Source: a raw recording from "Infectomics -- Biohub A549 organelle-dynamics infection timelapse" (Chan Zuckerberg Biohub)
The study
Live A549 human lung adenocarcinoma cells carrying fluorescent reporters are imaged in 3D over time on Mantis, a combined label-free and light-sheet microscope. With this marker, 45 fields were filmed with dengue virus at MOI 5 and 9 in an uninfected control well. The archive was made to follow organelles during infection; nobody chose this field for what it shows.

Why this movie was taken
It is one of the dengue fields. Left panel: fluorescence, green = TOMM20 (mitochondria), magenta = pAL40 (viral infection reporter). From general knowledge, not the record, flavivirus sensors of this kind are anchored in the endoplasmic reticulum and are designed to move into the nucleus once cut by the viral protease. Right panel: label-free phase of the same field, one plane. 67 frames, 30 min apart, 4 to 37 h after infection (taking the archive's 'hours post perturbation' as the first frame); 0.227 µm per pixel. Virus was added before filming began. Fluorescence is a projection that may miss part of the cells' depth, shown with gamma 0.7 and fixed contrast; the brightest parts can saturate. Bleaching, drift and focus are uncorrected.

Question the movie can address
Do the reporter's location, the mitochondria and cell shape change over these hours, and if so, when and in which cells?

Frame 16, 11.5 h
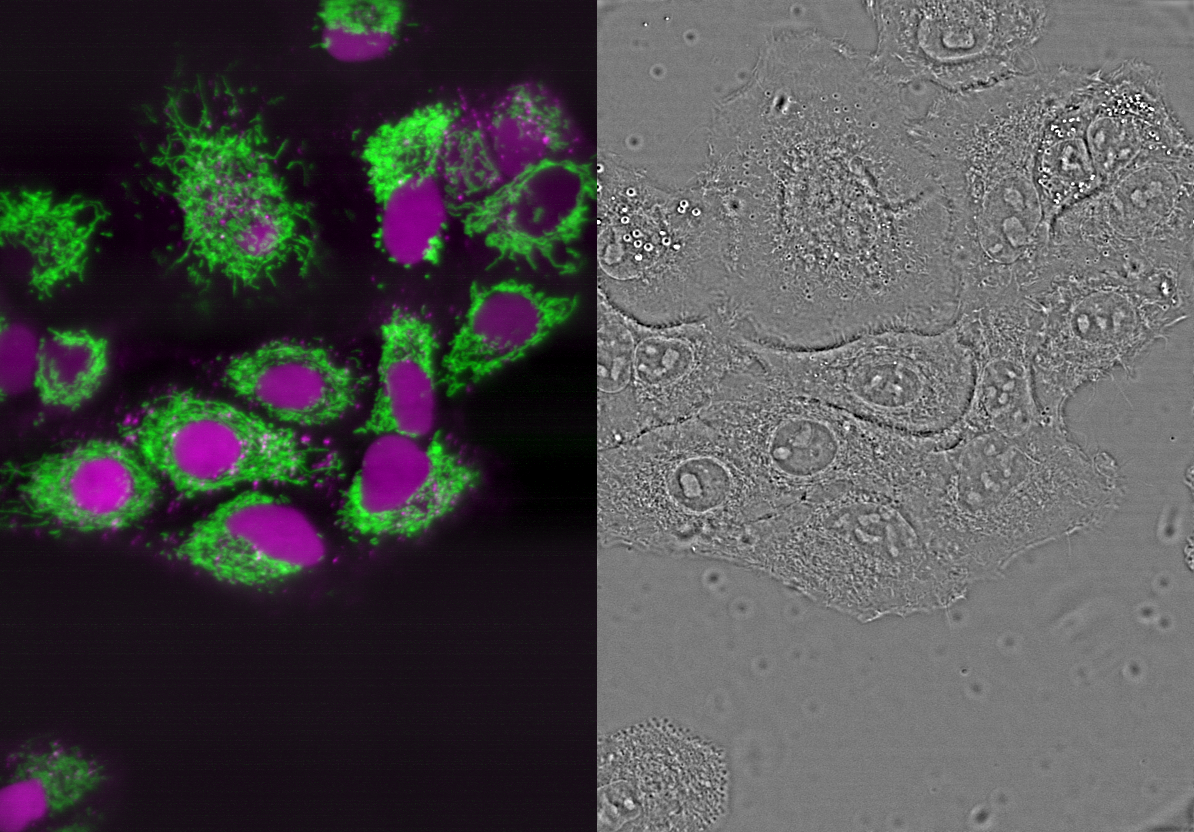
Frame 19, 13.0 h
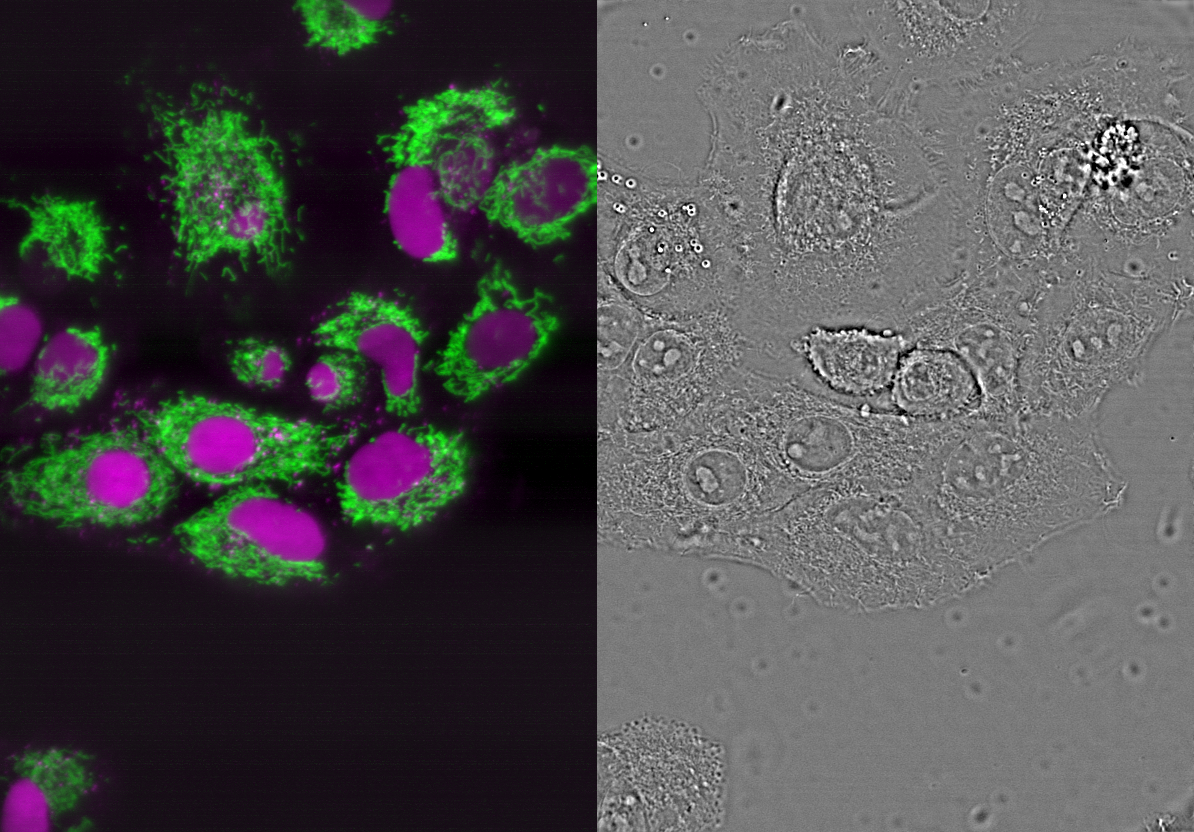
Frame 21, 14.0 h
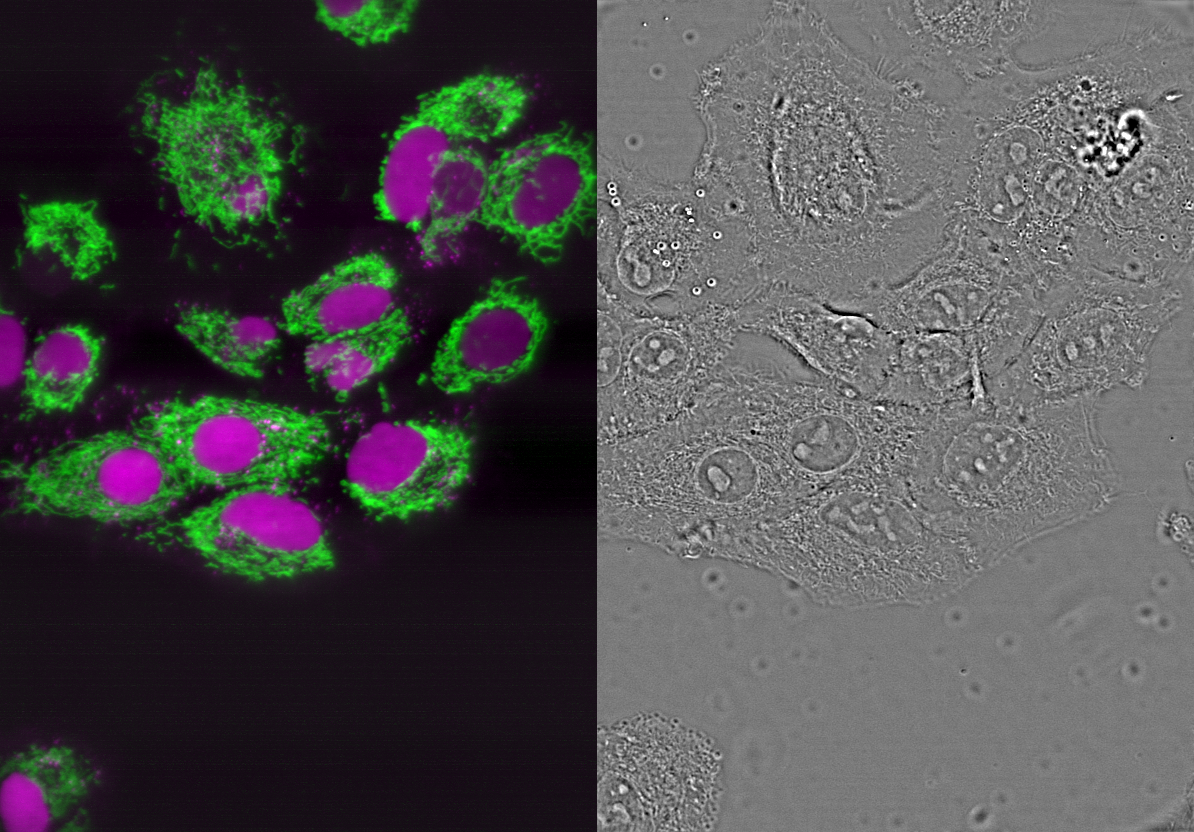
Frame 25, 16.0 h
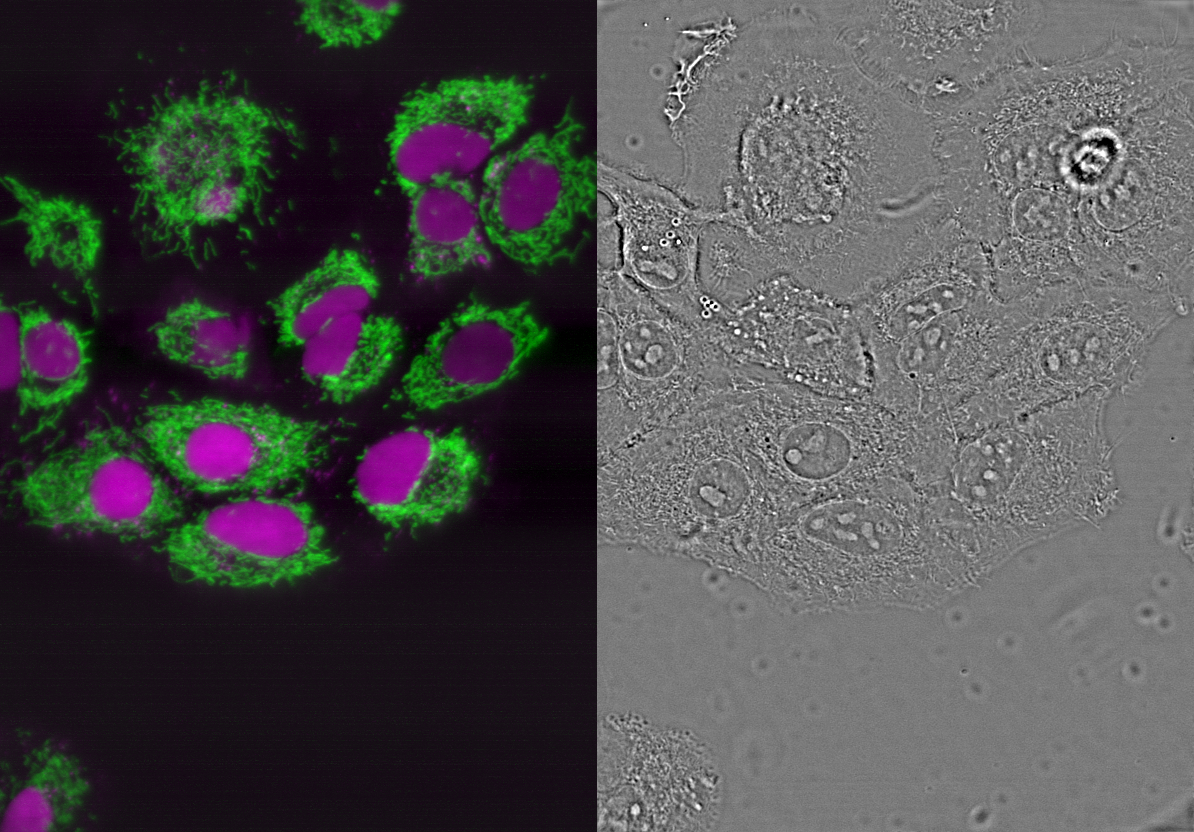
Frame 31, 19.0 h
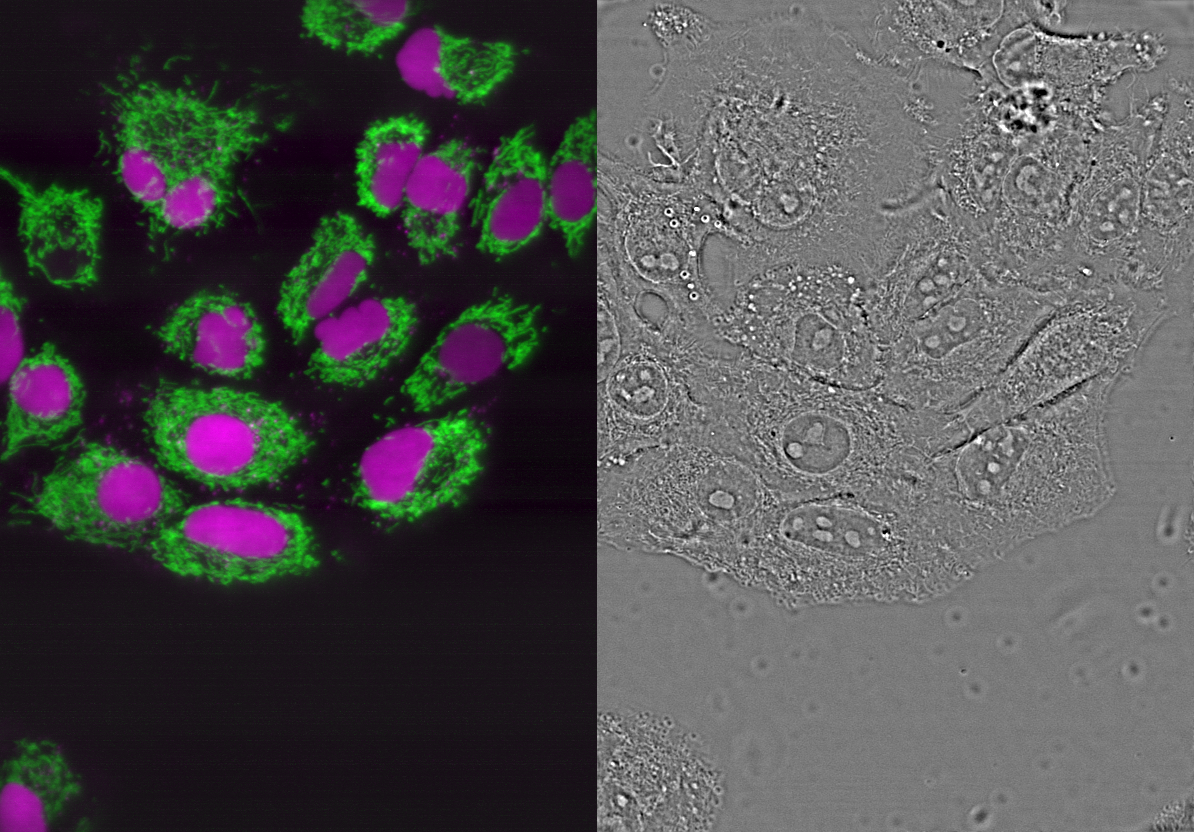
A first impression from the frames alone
One tripolar daughter loses most of its nuclear reporter and survives, while a sibling stays bright. Seen: this nucleus is clearly pAL40-filled at 11.5-16 h, dimmer than its neighbours by about 22 h and the dimmest in mid-field by 30-37 h. The cell stays spread with filamentous mitochondria. The sibling at the right of the lower cluster stays bright to 37 h. The late dim-nucleus cell is therefore not one that never responded; it filled and then faded. Inference: it may have lost the chromosome carrying the reporter in a tripolar, probably aneuploid, division and then diluted or degraded inherited protein. Falling reporter synthesis, falling protease activity or controlled infection are alternatives. Bleaching alone would not separate siblings in the same field.

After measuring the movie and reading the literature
One of three sister nuclei loses its reporter
In one cell family filmed after dengue virus was added, a cell split into three and all three daughters filled their nuclei with the infection reporter, but one then lost about five-sixths of it over 22 hours while staying alive, one stayed bright, and one brightened, partly faded and died.

What cannot be tested comes first: nothing here reports DNA, reporter copy number or virus, so why one daughter fades is open. The family is a single case.

That case is real. A binucleate A549 cell in a dengue field rounds at 8 h and divides into three. All 3 of 3 daughters fill their nuclei with pAL40. The right one stays bright to 37 h; the left brightens, halves and dies at 36-37 h; the upper, T, loses its reporter and remains spread and intact.

T lies against an equally bright foreign nucleus for hours, so a swap was the chief risk. Phase resolves it: T has four or five small nucleoli, its neighbour two large ones, and the pattern follows T through the fade.

T's nuclear median falls from 0.370 to 0.062, about 6-fold, half-life about 8 h; the right sibling goes 0.427 to 0.446. A fixed-disc repeat agrees. Area is steady, T does not divide and nothing is clipped. The projection may omit depth, but shared bleaching, focus or shading would not spare adjacent nuclei.

The useful test is outside the nucleus. If cutting had stopped while the cell still made sensor, uncut sensor should return to the cytoplasm. Uninfected cells measured identically hold a median near 0.06 late in filming, with a 5th percentile near 0.037; T holds 0.003-0.005. Nor does the cytoplasm brighten as the nucleus dims, so the protein is not simply leaking out. I infer that T nearly stopped supplying sensor, the early filling having come from inherited protein. Faster degradation remains possible, and a bright neighbour also has dark cytoplasm, so that sign counts only together with the fading nucleus.

Chromosome loss is plausible: tripolar daughters often survive with variable chromosomes (PMC13325660), and T is the smallest sister. But the bright neighbour from an ordinary division has a nucleus nearly as small, the left sibling also fades, and 5 of 20 automatic tracks in four dengue movies end at 0.40-0.50 of peak. T, at 0.21, is the only one below 0.40. Silencing or other down-regulation is therefore at least as likely.

No paper accompanies the record; the closest sensor paper, PMC9640912, describes increasing nuclear signal. What is left as new is one traced example of a sensor-positive cell turning nearly sensor-negative while alive. It shows neither gene loss nor controlled infection. FISH for the reporter locus with viral protein staining in traced families would decide.

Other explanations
1. Silencing, innate response or virus-linked shutdown of reporter expression, unrelated to chromosomes: fits T, and fits L and the milder fades elsewhere. About 43%, slightly ahead of chromosome loss. 
2. Loss of reporter-bearing chromosome(s): fits the tripolar division, T's smallest nucleus (median area 2,058 px against 3,722 R and 4,062 L) and the rise-then-decay course; but P2, from an ordinary division, is nearly as small (2,386 px) and stays bright, so small size is not diagnostic. About 32%. 
3. Faster reporter degradation with synthesis continuing: about 12%. 
4. Protease lost or infection controlled, reporter still made: contradicted by the absent uncut pool against the A2 reference. About 5%; control combined with lost synthesis is not excluded. 
5. Bleaching, drift, focus, light-sheet shading or projection: R is flat, neighbours p1 and P2 stay bright beside T, and A2 cytoplasm falls only 0.077 to 0.063 over frames 20-67. About 3% as main cause. 
6. Tracking swap with P2: rejected by nucleoli and phase boundary. Under 3%. 
7. Mother formed by fusion of reporter-rich and reporter-poor cells: before filming, untested; a variant of rival 2.

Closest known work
Nearest opened for the division: PMC13325660 (passages): spontaneous tripolar mitosis, often after cytokinesis failure, gives daughters that mostly survive over 24 h (99.4% in MCF10A) and are polyploid or chromosomally variable. Same division type; no virus and no reporter loss in the passages read. 
Nearest opened for the sensor: PMC9640912 (passages): ER-anchored dengue-protease reporter, nuclear signal from about 8 h increasing through the time course, filmed 20 h. Same principle; no fading daughter in the passages read. pAL40 is not identified there as the same construct. 
PMC5355243 (abstract only): binucleate bronchial cells make aneuploid daughters by multipolar division. PMC7039541: tried, not available. 
Left as new: a single example in which sensor-positive tripolar sisters diverge and one becomes almost sensor-negative while alive. Searches found no match; that is weak evidence of absence.

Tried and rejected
Discarded: a first segmentation that mislabelled T as R after frame 20; replaced by hand-seeded tracking checked on overlays. Residual errors when nuclei touch (L at frame 13) and after L rounds up (65-67). 
Rejected: swap, dilution, leakage, saturation, general bleaching. The fixed-disc repeat removes outline dependence. 
Projection: the archive projection may miss depth, so summed values are not true 3D totals and a slow change in T's height cannot be fully excluded; but a smooth 6-fold nuclear loss with steady area and visible mitochondria, beside bright nuclei, is hard to make that way. 
Against the reading: P2's dark cytoplasm, P2's small nucleus, L's fade, and 5 of 20 tracks at 0.40-0.50. The deepest other candidate (B4) also broadened (summed ratio 0.78); the B2 sisters faded together.

